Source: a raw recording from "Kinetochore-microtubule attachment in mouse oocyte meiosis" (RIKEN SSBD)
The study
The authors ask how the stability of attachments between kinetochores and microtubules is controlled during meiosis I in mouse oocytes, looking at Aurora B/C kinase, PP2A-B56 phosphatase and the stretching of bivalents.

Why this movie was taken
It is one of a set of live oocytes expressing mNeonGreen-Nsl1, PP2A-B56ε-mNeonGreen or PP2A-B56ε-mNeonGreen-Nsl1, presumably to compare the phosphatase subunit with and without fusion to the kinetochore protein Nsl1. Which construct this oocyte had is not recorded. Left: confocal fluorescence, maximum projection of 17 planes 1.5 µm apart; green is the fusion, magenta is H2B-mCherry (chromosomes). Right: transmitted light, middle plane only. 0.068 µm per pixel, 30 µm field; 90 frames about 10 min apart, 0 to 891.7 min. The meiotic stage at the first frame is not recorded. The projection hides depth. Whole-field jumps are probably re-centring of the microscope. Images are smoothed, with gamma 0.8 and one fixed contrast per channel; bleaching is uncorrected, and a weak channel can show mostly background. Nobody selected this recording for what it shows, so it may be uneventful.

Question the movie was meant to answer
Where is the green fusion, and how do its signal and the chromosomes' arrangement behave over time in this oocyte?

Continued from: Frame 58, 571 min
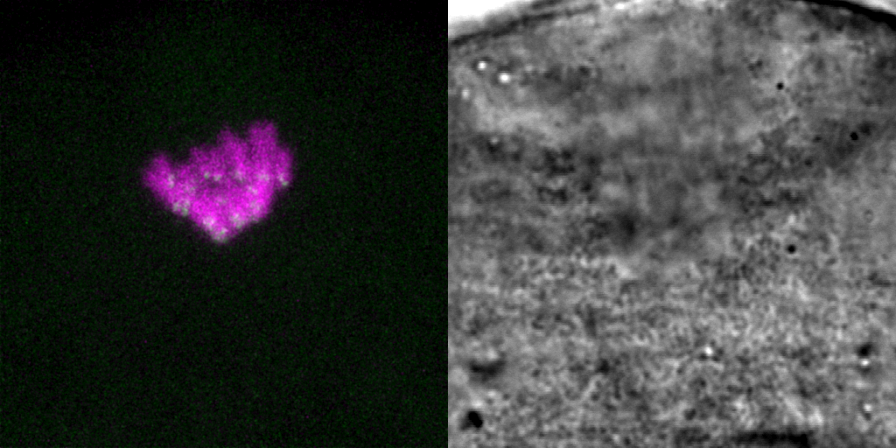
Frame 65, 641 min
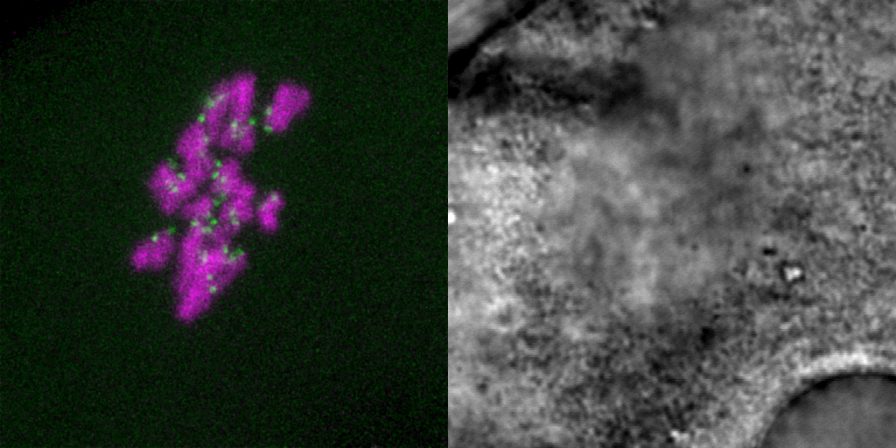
The oocyte passes from telophase I toward meiosis II: its retained chromosomes pack together, then individualise again without visibly rebuilding a nucleus. The wedge rounds up by 581 min and stays a compact cluster about 8 µm across until 601 min. By 621 min chromosome arms project from it, and between 621 and 641 min it opens into an irregular band nearly 17 µm long with several separate bodies. Rotation into view could add length, but the new gaps show real loosening. CDK1 activity has probably risen again, and new spindle microtubules are probably spreading the dyads, as expected of prometaphase II.

Fusion foci stay scattered and faint in the cluster, then brighten by about a third to a half as it opens, often paired and facing inward with arms outward. Paired foci could be sister kinetochores. They remain dimmer than before anaphase. Because the drop began before the chromosomes packed, it was probably a partial, temporary loss or a change in depth, with crowding adding to it. The cytoplasmic haze grows steadily over the same hour, so the free pool is being refilled, probably by continued synthesis. No ordered plate has formed, and the partner set remains out of view.

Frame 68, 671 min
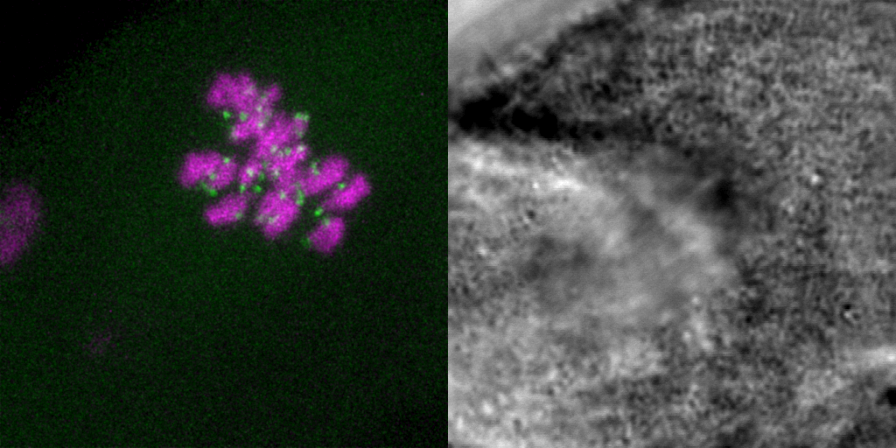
The oocyte's dyads are now individualised but unaligned, as expected of prometaphase II. By 651 min the band loosens into slender, near-parallel chromosomes, some about 5 µm long, with two lying apart on one side. By 661 min most look shorter and spread into an open group. By 671 min the outliers have closed in and the set spans about 12 µm, with arms splayed around a crowded centre. Probably new spindle microtubules and chromosome motors first disperse the dyads, then gather them; turning in depth could explain part of the shape change.

Fusion foci remain sharp. At 661 min several outer dyads carry two on the same inward side, as expected of sister kinetochores engaging the spindle but not yet pulled to opposite poles. No plate exists.

A dimmer, blurred H2B-mCherry mass without clear foci enters at the edge, about 17 µm away. It could be the partner set in the polar body, but it is cut off, so equal segregation remains unverified.

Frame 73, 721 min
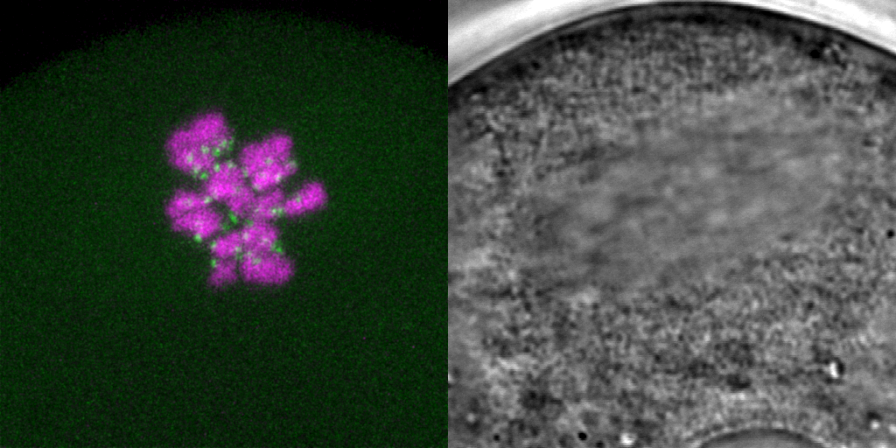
The oocyte has built a visible meiosis II spindle, but its dyads have not formed a narrow plate, so it remains in prometaphase II. By 721 min a smooth, striated, organelle-poor body about 20 µm long lies roughly parallel to the nearby cortex, with the chromosomes around its middle. Its dense microtubules probably exclude organelles. Striations are already present at 681 min; the sudden clarity at 721 min comes with a jump in the field and a changed view of the cell, so it does not date spindle assembly.

The dyads keep rearranging: they form a rounded group by 701 min, open a small central gap by 711 min, and are regrouped into clumps at 721 min. Many outer ones keep fusion foci inward and arms outward, probably engaging the spindle surface before stable biorientation. The group and striations turn the same way, suggesting rotation of the spindle or oocyte.

The fusion persists as sharp, often paired foci, supporting kinetochore localisation in meiosis II. The possible polar-body chromatin leaves view.

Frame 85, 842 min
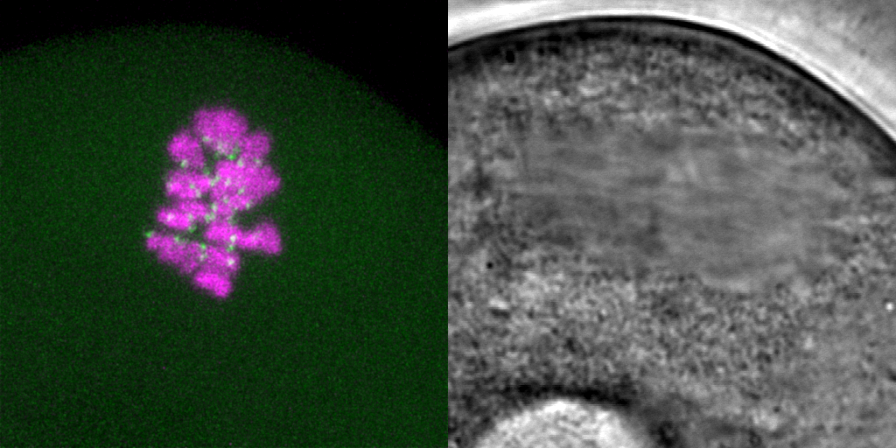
The oocyte gathers its dyads into a looser version of a metaphase II plate, but alignment is still incomplete nearly five hours after anaphase I. In other mouse oocytes congression in meiosis II takes roughly an hour once the chromosomes individualise (PMC6680117), so this is slow. The group first spreads, to about 12–13 µm along the spindle at 772–782 min, then narrows to about 9 µm by 842 min, while staying about 13 µm across. Spindle microtubules and chromosome motors probably push and pull dyads toward the equator. The striations now run straighter over roughly 22 µm, with the dyads near the middle, and they turn by about 20° along with the chromosomes, again suggesting whole-spindle rotation.

Individual dyads still lag. One on the poleward side stands clear of the group at 731 min, touches it again by 752 min, stands clear once more at 772–792 min and has rejoined by 822 min, its foci inward and arms poleward, so its position fluctuates. At 842 min a dyad on the other side carries a focus at its outer tip, so orientation is mixed and biorientation is not assured.

The fusion persists at kinetochores, often in pairs. Sister chromatids show no separation, consistent with the arrest expected before fertilisation, though not proof of it.

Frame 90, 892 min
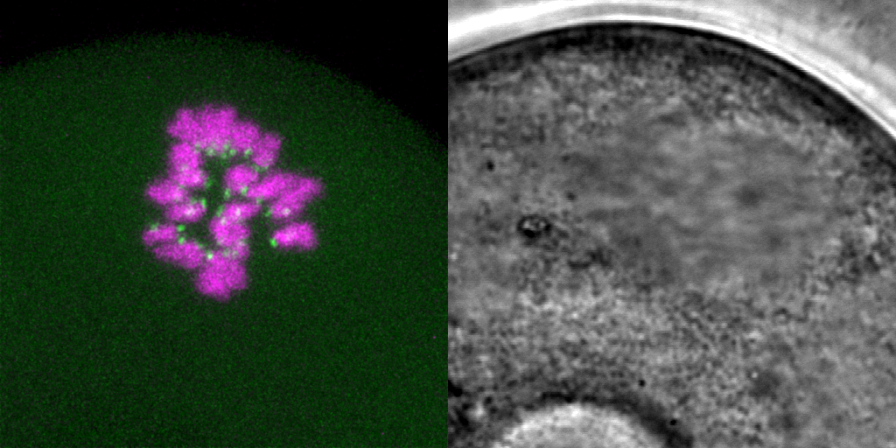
The oocyte does not hold its developing metaphase II plate, so my earlier reading of steady congression was too optimistic. Between 852 and 862 min the dyads spread from about 9 to 12 µm along the spindle, then fluctuate between 11 and 12 µm, still about 13 µm across. A chromosome-poor centre opens, with many fusion foci facing it and arms splayed outward, probably because unbalanced kinetochore attachments leave dyads around dense spindle microtubules.

The spindle may also be tilting: its smooth zone looks shorter and its striations fade, so part of the widening could be a plate seen obliquely. Tilt alone does not readily explain one dyad separating by 862 min, rejoining by 882 min and standing apart again at 892 min, a bright focus at its inner tip.

The recording ends before stable alignment, with no sister separation seen. The fusion's sharp foci persist at kinetochores, as through most of both divisions, but localisation alone cannot identify the construct. The cytoplasmic haze is now as strong as before nuclear breakdown or stronger and stops at the oocyte's edge, so it is signal from inside the cell, probably replenished free fusion with some autofluorescence.

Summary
Meiosis I separates homologues: chiasmata hold each bivalent together while microtubules pull its kinetochores, so opposing attachments stretch it. Aurora B/C loosens faulty attachments and PP2A-B56 opposes this.

Here the nucleolus and nuclear boundary disappeared at 50–60 min, and chromatin condensed into about 19 countable bodies by 170 min. Many bivalents first turned both kinetochores inward. One was stretched between opposed foci by 230–240 min; others followed, sharing an axis by 281 min and stretching to almost 7 µm by 311 min. A plate formed by 341–361 min but stayed unstable, with one bivalent displaced from 371 min until about 521 min. The plate was tightest at 531 min, with kinetochores in two rows along its edges; the rows moved apart by 541 min and homologues had parted by 551 min, about eight hours after breakdown. The retained set compacted by 571–601 min, then reopened without visible nuclear rebuilding. Its dyads approached a metaphase II plate by 842 min but spread again by 892 min. Microtubules were unlabelled, so attachments are inferred.

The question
The movie answers this well for location and arrangement, partly for amount. The fusion starts in bright nuclear patches and a faint coat on all chromatin (0 min) and loses most of both at breakdown (40–60 min). It then persists as kinetochore-like foci on inward-facing bivalents (240 min), at the ends of stretched ones (311 min), leading poleward at anaphase (551 min) and on dyads (892 min). The foci roughly double in brightness between the hour after breakdown and 311–341 min, then hold until 541 min, so the fusion is not lost as bivalents stretch. They dim by about a third by 551 min, before the chromosomes pack, stay dim to about 621 min and partly recover in meiosis II. The cytoplasmic haze does the opposite, falling almost to nothing by 341 min and rising from about 521 min to at least its starting level. It stops at the oocyte's edge, so it comes from inside the cell. Of three other recordings in the set, two show similar sharp foci and one shows none or only faint ones; this favours an Nsl1-containing fusion here but cannot say which. Absolute amount per kinetochore and effect on attachment stability remain unknown, because the constructs are unlabelled and depth varies. Equal segregation was not seen.

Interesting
1. Nuclear fusion is lost abruptly at breakdown: the signal on chromatin falls by about three quarters between 40 and 50 min. A centromere- and chromatin-associated pool may be released into the much larger cytoplasm. The loss is clear, its cause uncertain. Integrated 3D intensity, a centromere marker and FRAP could test this.

2. Kinetochore and cytoplasmic fusion change in opposite directions. Loading would brighten kinetochores and deplete the free pool; later synthesis could refill it. In one other oocyte the haze recovered while a plate without visible anaphase persisted, so anaphase may not be the trigger. I am confident of the trends, less of the cause. Photoconversion and blocking protein synthesis would separate these.

3. One bivalent leaves a fairly ordered plate at 371–381 min, stays compact for about two hours and is nearly back by 521 min, keeping foci on both sides; anaphase follows by 551 min. It may have lost and regained attachment to one pole. Checkpoint delay is possible, but in mouse oocytes a few misaligned bivalents usually signal only weakly (PMC3898714), so the timing could be coincidence. Label microtubules and Mad2, and briefly inhibit Aurora B/C or Mps1.

4. Dyads remain unaligned over five hours after anaphase I, against roughly an hour for congression in other mouse oocytes (PMC6680117), and the plate loosens at 852–892 min. Another oocyte of this set also ended with spread dyads. Weak sister-kinetochore attachments, excess phosphatase if B56ε is present, imaging stress or a tilted spindle could explain this. I am moderately sure alignment is incomplete. Test with 3D spindle imaging, known constructs, uninjected controls and sparser illumination.

